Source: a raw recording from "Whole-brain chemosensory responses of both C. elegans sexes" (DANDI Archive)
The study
Adult C. elegans hermaphrodites and males, NeuroPAL strain with GCaMP6s in all neuronal nuclei, were held in the U-shaped trap of a microfluidic chip so that head and tail share one field. Food, pheromone, odour, salt, osmotic and toxic cues were flowed past the nose in random order, each for 15 s followed by 45 s of buffer. The collection was made to compare chemosensory responses across the brain between the sexes.

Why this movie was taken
It is one recording of many, a flow-switch control in one adult male (20220701_m2). Plain buffer is delivered from 15.4 to 30.1 s, with buffer before and after; it is the first presentation of this stimulus in the recording. Left panel: whole field, head on the left (nose up), tail on the right, mid-body out of view; green is GCaMP6s (brighter means more calcium), magenta a calcium-insensitive red marker of neuronal nuclei. Small specks along the body can be gut autofluorescence. Right panel: the same head enlarged 2x, GCaMP6s alone in gray. Left-panel pixels are 0.4 µm. The clip is 160 frames, 0 to 59.77 s, an excerpt of 4981 volumes. Each frame is a maximum projection of 23 spinning-disk planes, so depth is lost and nuclei can overlap. Contrast is fixed; motion and bleaching are not corrected. Nobody chose the clip for what it shows; it may be uneventful.

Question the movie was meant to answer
Does calcium in head or tail neuronal nuclei change around the buffer switch, and if so when and where, or is any activity unrelated to it?

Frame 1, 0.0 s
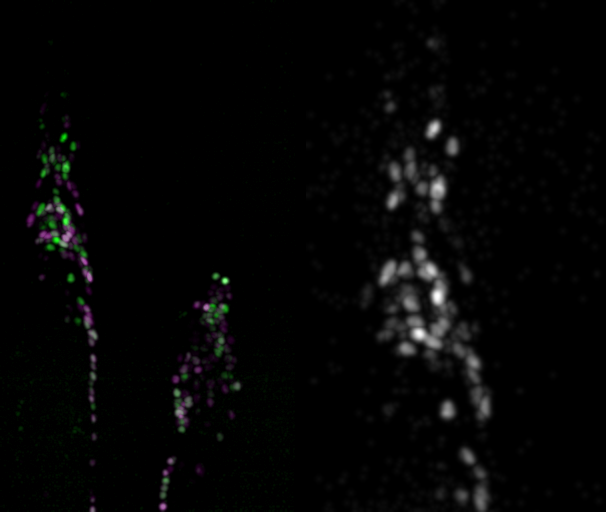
The nervous system of an adult male worm is bathed in buffer and in its ongoing, unstimulated state, about 15 s before the flow switch. The male has 387 neurons, against 302 in the hermaphrodite, and many of the extra ones serve mating in the tail. In the head, nuclei cluster in the anterior ganglion and then, behind a sparser zone where the nerve ring neuropil probably lies, in the dense lateral and ventral ganglia, which trail into the single-file ventral cord. The tail's crowded nuclei probably include preanal, lumbar and ray neurons.

Amphid neurons normally sample the fluid through dendrites ending at the nose, while their cell bodies sit behind the nerve ring. They pass signals to interneurons and motor neurons there, and depolarisation admits calcium, which nuclear GCaMP6s reports with a lag of seconds. Because buffer replaces buffer, the switch should offer little chemistry, testing instead for responses to flow or pressure and for spontaneous activity.

GCaMP6s is already uneven: a few nuclei in the lateral and ventral ganglia and two near the tail tip outshine their neighbours, while others show mainly the red marker. These may be active cells, but differences in expression or overlap in depth could look the same, so only changes over time will tell.

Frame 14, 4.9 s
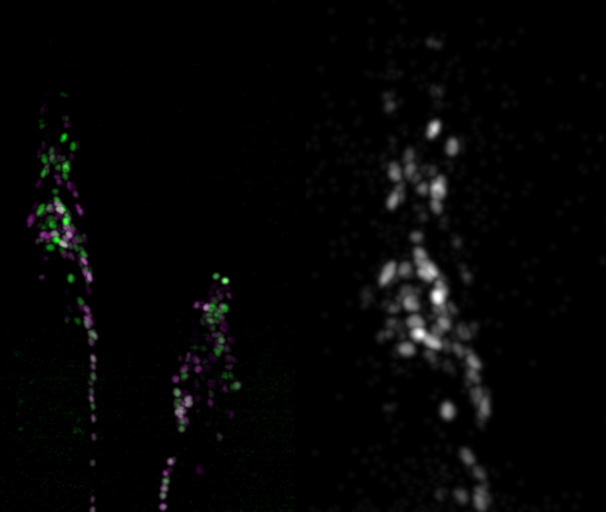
The male's nervous system rests for about 4 s and then begins to change state, some 10 s before the switch. From 4.1 to 4.9 s a linked set of nuclei starts to gain GCaMP6s: the packed nuclei just behind the nerve ring, the elongated nucleus in the posterior lateral and ventral ganglia, and, in the tail, a nucleus at the cord end of the tail cluster and several in the posterior ventral cord. By 4.9 s most are about 20 to 35% above their starting level. A smaller set, including a ventral cord nucleus and cells in the lateral ganglia, has meanwhile begun to dim from about 3 s.

Neighbouring head nuclei stay in place to within about 0.1 µm, so tissue tilt does not explain the change. Two nuclei seem to merge only because one between them brightens. Opposite, simultaneous changes from head to tail suggest a switch between motor command states; AVA interneurons, for instance, drive A-type motor neurons along the cord for backward movement [PMC5780044]. These cells are not identified here.

Anterior ganglion nuclei are nearly level. The brightest ganglion nuclei and the brighter tail-tip nucleus are at or near saturation, so their calcium cannot be judged.

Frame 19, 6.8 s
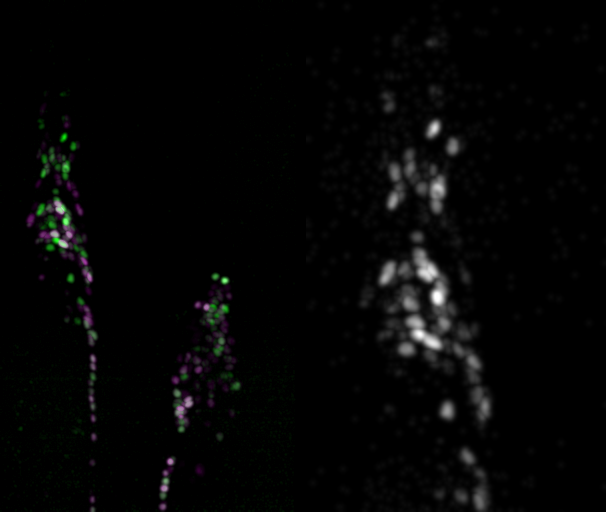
The male's nervous system is moving into a shared active state about 9 s before the switch, in the head, ventral cord and tail together. The elongated nucleus of the posterior lateral and ventral ganglia gains GCaMP6s to about 75% above its starting level and nearly matches its bright neighbour. The packed nuclei behind the nerve ring rise with it, a posterior cord nucleus near the tail doubles, and ventral cord nuclei further forward climb more slowly. Another cord nucleus and several lateral ganglion cells keep dimming.

A rise over a second or two suits the slow, graded depolarisation of many worm neurons, and its split into rising and falling groups fits opposed backward and forward motor circuits. In immobilised worms such states run through the cord and tail as well as the head [PMC7014571]. The cause is internal, since nothing has yet been delivered.

The red marker strengthens in the same nuclei, in step with GCaMP6s and relatively more strongly. A depth shift should change both signals by a similar fraction in neighbouring cells too, so the red channel evidently also carries calcium-dependent light and is no independent motion reference.

Most anterior ganglion nuclei and the tail-tip pair show little change.

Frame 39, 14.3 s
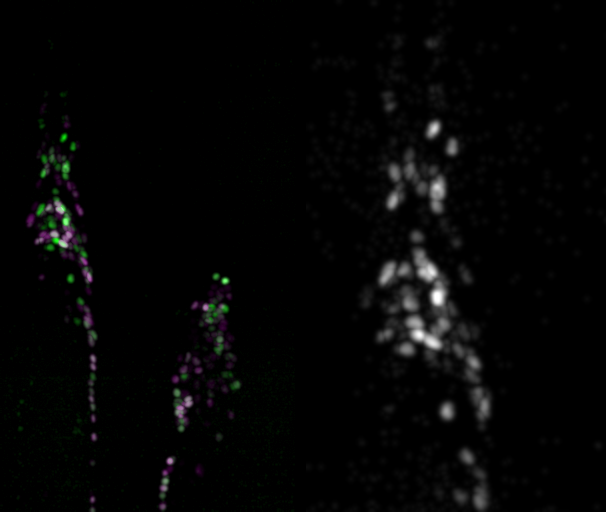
The male's shared active state peaks and begins to end before any switch. The elongated nucleus in the posterior lateral and ventral ganglia reaches about twice its starting GCaMP6s at 10 to 11 s, as do the nuclei of the posterior ventral cord; cord nuclei further forward peak at about 11 to 12 s. All then turn down together from about 12 to 13 s, and by 14.3 s the elongated nucleus has lost about a sixth of its peak.

As they fall, a second group takes over. A weak nucleus at the edge of the same head cluster roughly doubles its GCaMP6s, and one just behind the nerve ring gains about a third, both starting near 11.7 s. Such a hand-over has a known counterpart: when the reversal interneuron AVA falls in immobilised worms, an SMD head motor neuron rises, as at the turns that follow reversals [PMC7014571]. The cells here are unidentified, so the likeness is only in the sequence.

The red marker follows each rise and fall, again without nuclei being displaced, so calcium explains these changes better than slow tilt. Because the transition has already begun, anything that follows the switch must be judged against a system already changing.

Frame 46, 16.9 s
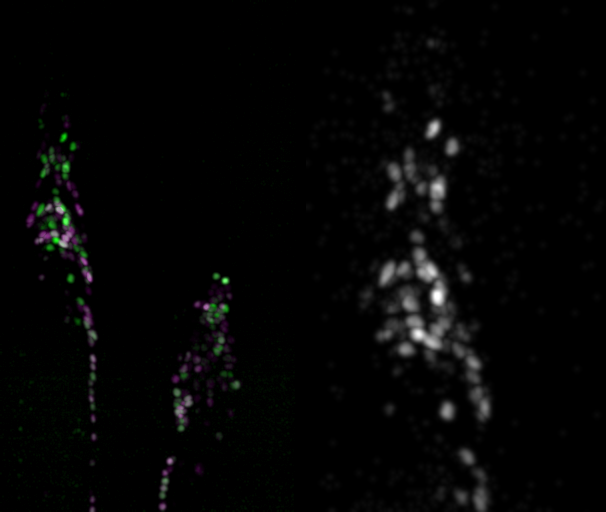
The male's nervous system is already half-way out of its active state when buffer replaces buffer at 15.4 s. The elongated head nucleus keeps losing GCaMP6s, and ventral cord nuclei have fallen half-way from their peak by about 15 s, so this decline cannot have been caused by the switch. The two cells that rose from 11.7 s stay high, another lateral head nucleus reaches its maximum, and the cord nucleus that had dimmed during the active state begins to recover at about 16 s. This is how a motor system would look while passing from one command state to the next.

The switch itself leaves a small, probably mechanical trace. At 15.4 to 15.8 s some nuclei across the head change abruptly within a frame or two, some brighter and some dimmer; the bright, most anterior nucleus of the anterior ganglion then sits about 8% below its earlier level. So sharp and mixed a change fits a pressure pulse moving tissue slightly in depth better than neuronal firing, which nuclear GCaMP6s would report more slowly and with consistent sign in a given circuit.

No clear sensory response stands out in these first 1.5 s.

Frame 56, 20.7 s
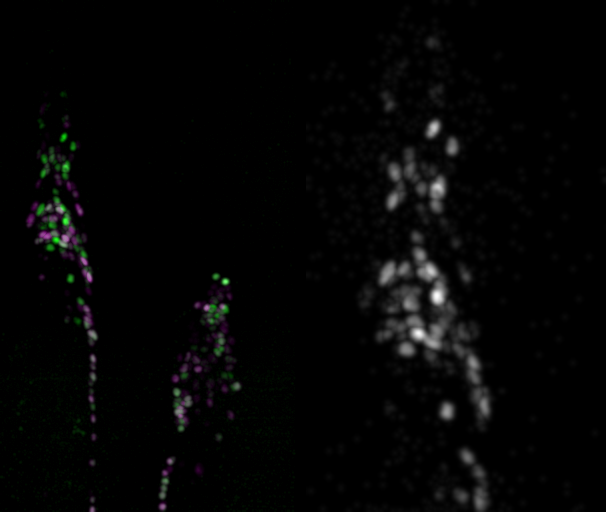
About 5 s into the buffer pulse the male's nervous system has left its first active state, and a different set of neurons is taking over. The elongated posterior head nucleus and the packed nuclei behind the nerve ring are back near their starting GCaMP6s. The cord nucleus that was dim during the active state has recovered to its starting level, and another further back begins to rise from about 18 s. Opposite behaviour of these cord cells and those that fell fits antagonistic forward and backward motor neurons.

One event deserves attention as a possible response. Two neighbouring, previously faint nuclei in the middle of the lateral and ventral ganglia switch on from about 17 s, 1.5 s after the flow change, gaining some 20 to 60% in GCaMP6s and several-fold in the red channel. Flow or pressure could drive them. They also follow directly on the state transition that began before the switch, so they may be the next step in an internal motor sequence; a single trial cannot separate the two.

No broad, coordinated response follows buffer arrival; anterior ganglion nuclei, apart from the step at the switch, remain nearly level.

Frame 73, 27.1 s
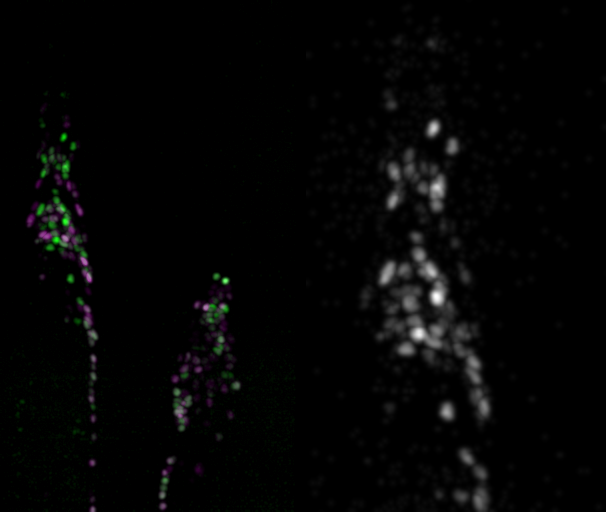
Nearly 12 s into the buffer pulse the male's nervous system has settled into a state opposite to the first. The elongated posterior head nucleus, the packed nuclei behind the nerve ring and their partners in the cord and tail keep sinking, now below their starting level. Other motor-region cells are high: a ventral cord nucleus climbs until about 27 s to well over twice its value at the switch, and one in the posterior cord near the tail jumps at 21 to 23 s before easing. Their opposition to the first group suggests a forward-like command state, probably sustained by internal drive.

The two cells that had peaked as the first state ended, at the edge of the posterior cluster and just behind the nerve ring, fade by about a third to two-fifths. This separates them from both groups and fits a brief transitional role.

The pair that switched on near 17 s stays raised but starts to weaken from about 24 s, while buffer is still flowing. It remains the only candidate for a pulse-related response, and its early fading favours neither a sustained sensory drive nor an internal sequence decisively. The elongated cell's fall is not an isolated event; it belongs to a circuit extending along the body.

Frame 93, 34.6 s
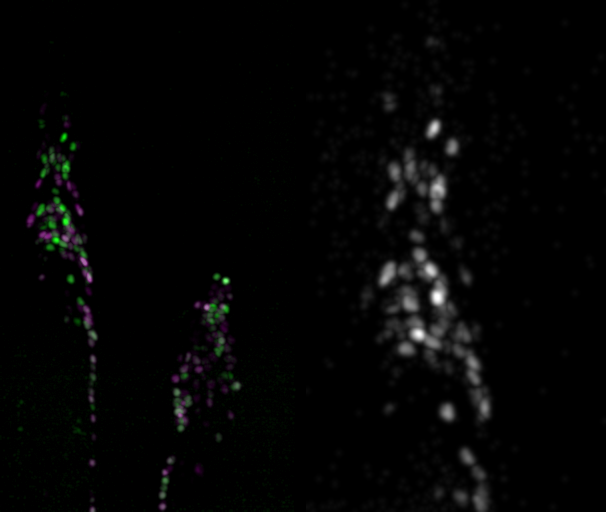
The male's nervous system carries its second state through the end of the pulse, with no broad off-response by 4.5 s after buffer switches back. The first group, including the elongated posterior head nucleus, is nearly level at its low, and its cord and tail partners stay low too.

The flow change at 30.1 s again leaves an abrupt trace: within one frame, at about 30.4 s, some nuclei brighten and others dim by roughly 10%, and the most anterior bright nucleus regains what it lost at onset. The mixed signs and speed point to a pressure shift, not firing.

Two slower changes near offset could be neuronal. The mid-ganglion pair that switched on near 17 s loses half its red-channel signal by about 31 to 33 s, with GCaMP6s falling too, though the decline was under way before offset. Beside the brightest posterior nuclei, another cell stops falling at about 30 s and rises over the next few seconds. Either could reflect flow, but both could equally be steps of the continuing internal dynamics.

A faint nucleus at the posterior edge of the anterior ganglion has also appeared, brightening from about 27 to 30 s, before the switch, which makes flow an unlikely cause.

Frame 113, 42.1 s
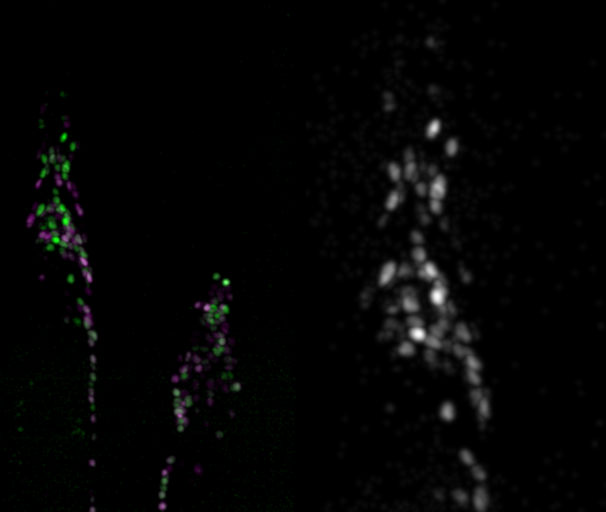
The male's nervous system stays in its second, forward-like state 12 s after the switch back, while several head neurons climb slowly within it. Near the posterior edge of the anterior ganglion, a faint nucleus already visible at 34.6 s gains further GCaMP6s, and a second one nearer the midline rises by about 60%. Where the ganglia narrow toward the ventral cord, another gains about a quarter. Because these separate cells drift upward together over many seconds, with the red channel following, a shared build-up of activity is more likely than focus drift. All were already rising before 34.6 s, so a late response to offset is improbable.

The mid-ganglion pair that had been bright during the pulse is back at its resting level by about 37 s. The cell that began rising just after offset levels off, leaving a modest gain. The elongated posterior nucleus sinks slightly further, with its cord and tail partners also low.

No tail group joins the climb, and tail nuclei shift only slightly. Strong, widespread off-responses are therefore absent. Slow ramps like these would suit neurons tracking the duration of a motor state, though their identities are unknown.

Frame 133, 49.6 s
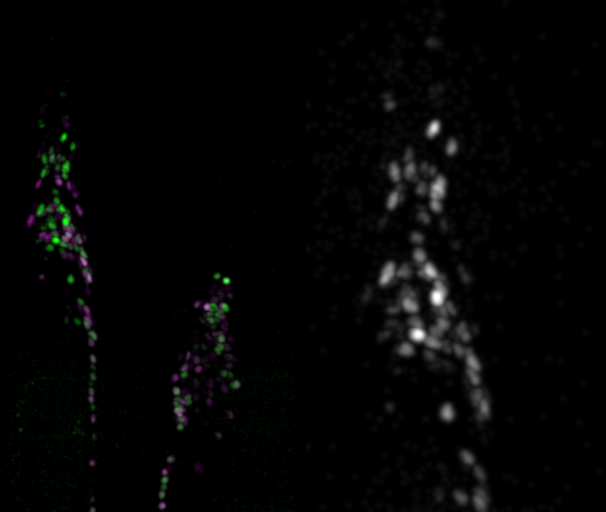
The male's nervous system holds the same state almost 20 s after the pulse, with its slow head ramps near their height. The midline neuron at the posterior edge of the anterior ganglion gains about another third in GCaMP6s, and its faint partner stays raised, fluctuating without returning to baseline. The cell near the start of the ventral cord has stopped rising and holds a plateau. Beside the brightest posterior nuclei, the cell that turned upward near offset edges higher. Gains in separate cells with head nuclei fixed to within about 0.1 µm point to sustained activity.

Other cells run the opposite way. Nuclei of the posterior ganglia that had been high after the first active state continue to fade, and the elongated posterior nucleus and its cord and tail partners remain at their lowest. Antagonism between groups, not bleaching alone, best explains such divergent trends.

The tail moves more than the head: it slides by roughly 0.5 µm toward its tip, mostly between 42 and 46 s. Several dim tail nuclei flicker during this shift, so those changes should not be read as firing. The cause is probably a weak contraction of the tail muscles.

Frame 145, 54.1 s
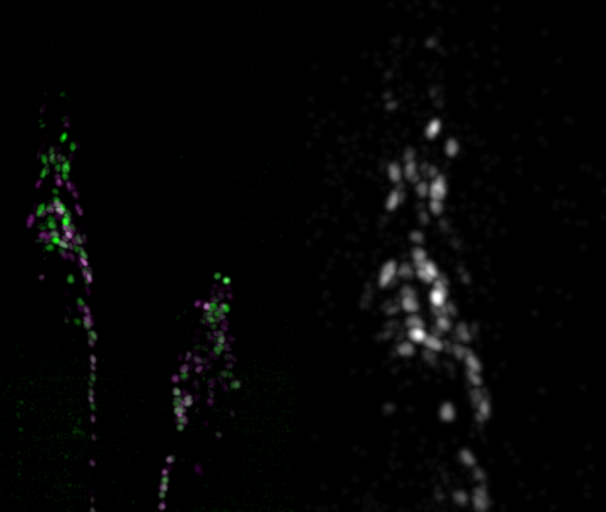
The male's nervous system switches state again 23 s after the pulse ended. The calm holds until about 53 s; then, at 53.4 to 54.1 s, the first group rises together from head to tail. The packed nuclei behind the nerve ring and the elongated posterior nucleus begin to gain GCaMP6s, the latter by nearly 30%, and the nuclei near the tail's preanal region and in the posterior cord gain some 30 to 70%. Ventral cord nuclei start upward as well.

At the same time the slowly climbing cells give way. Both neurons at the posterior edge of the anterior ganglion dim, the fainter losing about half, and the one near the start of the cord falls. Such a see-saw is the signature of competing command circuits and repeats the opposition seen at the first rise.

Head nuclei move less than about 0.1 µm, and both ends of the folded worm change together, so a twitch shifting tissue in depth is unlikely. The packed nuclei appear to broaden because one between them brightens. Stronger red marker in the same cells is expected, as that channel has followed calcium throughout.

No flow change accompanies the event, so it looks spontaneous.

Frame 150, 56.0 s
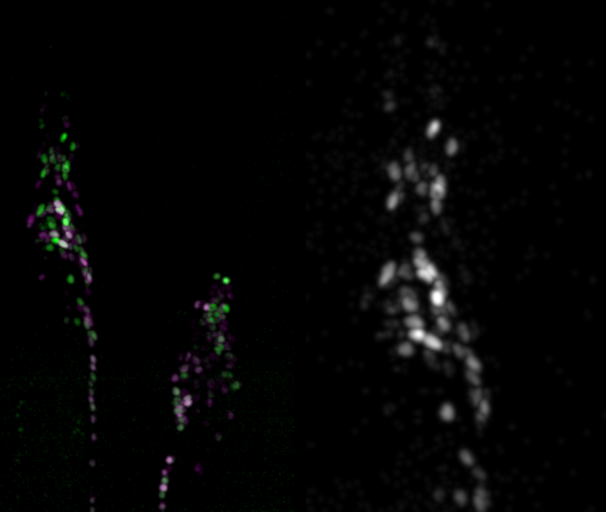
The male's nervous system is entering its active state for a second time, 26 s after the pulse ended and so unlikely to be tied to the switch. The elongated posterior nucleus climbs from 54.1 s to about twice its 49.6 s level, closing on its bright neighbour, and the packed nuclei behind the nerve ring brighten by about 40% in their upper members. In the tail, the nucleus probably in the preanal ganglion and those of the posterior cord are at least twice as bright as before, and ventral cord nuclei climb more slowly behind the head cells.

The opposed group continues down: both ramping neurons of the anterior ganglion's posterior edge lose more signal, the fainter becoming undetectable.

Head cells rising ahead of some cord motor neurons would fit command interneurons driving motor neurons through chemical and electrical synapses, as AVA does with A-type cells [PMC5780044], although differing expression and slow nuclear GCaMP6s could also delay the cord signal. The whole set behaved the same way in the rise that began near 4 s, which strengthens the case for one recurring motor-command network. These cells are unidentified, and a held worm cannot show whether it would have reversed.

Most anterior ganglion nuclei change little.

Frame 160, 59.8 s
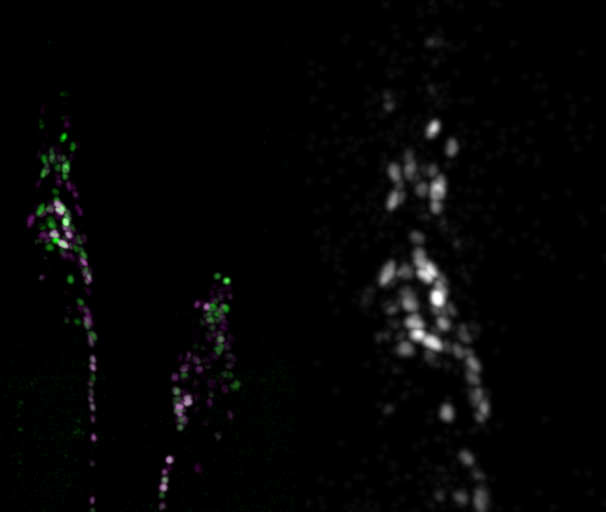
The male's nervous system ends the minute with its first network active again from head to tail. The elongated posterior nucleus gains until about 58 s and then levels off near its bright neighbour, and the packed nuclei behind the nerve ring hold their high level. Ventral cord nuclei and a posterior cord nucleus near the tail are still climbing toward the levels of the first episode. Cells of the opposed group, in the cord, posterior ganglia and anterior ganglion edge, are low, and a weak nucleus near the start of the cord dims further. The same cells therefore rose twice, about 49 s apart, which suggests a recurring motor command state.

Over the minute, neither turn into this state matches a flow change, and the fall between them began 2 to 3 s before buffer arrived. Only a mid-ganglion pair that was active from about 17 s to the low 30s, and one cell rising just after offset, fall close enough to the switches to be candidates, and the internal sequence could explain both. The flow changes themselves left abrupt, mixed-sign steps in some nuclei, probably mechanical. Weak sensory responses in faint or overlapping nuclei cannot be excluded.

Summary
In this male, chemosensory neurons sample fluid at the nose and pass signals to interneurons and motor neurons. Depolarisation admits calcium, which nuclear GCaMP6s reports with a lag. Buffer replaced buffer, so little chemical drive was expected, yet the nervous system was far from silent: it moved between opposed states spanning head, ventral cord and tail.

The first group rose from 4.1–4.9 s: packed nuclei behind the nerve ring, the elongated nucleus of the posterior lateral and ventral ganglia, and cord and tail nuclei. Many roughly doubled, peaked at 10–12 s and fell from 12–13 s. Transitional cells rose from about 11.7 s, then an opposed set of cord and head cells took over. Several head neurons, including two at the posterior edge of the anterior ganglion, climbed slowly until about 50 s. At 53.4–54.1 s these fell and the first group rose again, staying high to 59.8 s. Head nuclei moved only about 0.1 µm at either rise. The red marker rose and fell in the same cells without lag, so that channel also carries calcium-dependent light and is no evidence for depth shifts. This resembles the forward and reversal command cycle of immobilised worms, which also reaches the cord and tail [PMC7014571].

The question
Yes, calcium changes clearly in head and tail nuclei, but most of the activity is unrelated to the switch. Both rises lie far from it, and the fall that spans buffer onset (15.4 s) began 2–3 s earlier. A similar fall in another male's buffer control also began before its switch. Two local changes remain candidates: a mid-ganglion pair switched on at about 17 s and lost half its signal by 31–33 s, and one posterior ganglion cell turned upward just after offset. Both also fit the continuing internal sequence, and one trial cannot decide. The switches themselves caused abrupt steps of about 10% and mixed sign in some nuclei, with a matching step near 30.4 s in other recordings, so these are probably mechanical. No widespread sensory response is seen; weak ones cannot be excluded, and the brightest head nuclei and one tail-tip nucleus are too close to saturation to judge.

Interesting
1. The same head, cord and tail cells rose twice, about 49 s apart, against cells that fell. Confidence is high that this is coordinated activity, moderate that it is a motor command cycle and low on identity. NeuroPAL identification of AVA, AVB and the A- and B-type motor neurons, across all 4981 volumes, would test it.

2. The mid-ganglion pair was active for nearly the length of the pulse. In other work, switching between identical buffers evoked weak sensory and command responses [PMC13661047], so a flow response is possible; post-state activity is the rival. Confidence is low. Aligning all buffer presentations, and all spontaneous state endings without a switch, would separate them.

3. The red channel reports calcium here, with GCaMP6s following it in a roughly constant proportion in many nuclei. Spectral bleed-through or exchanged channel labels could explain this. Confidence is high for the covariation and low for its source. Imaging single-fluorophore worms would settle it, and red-normalised traces should be avoided until then.

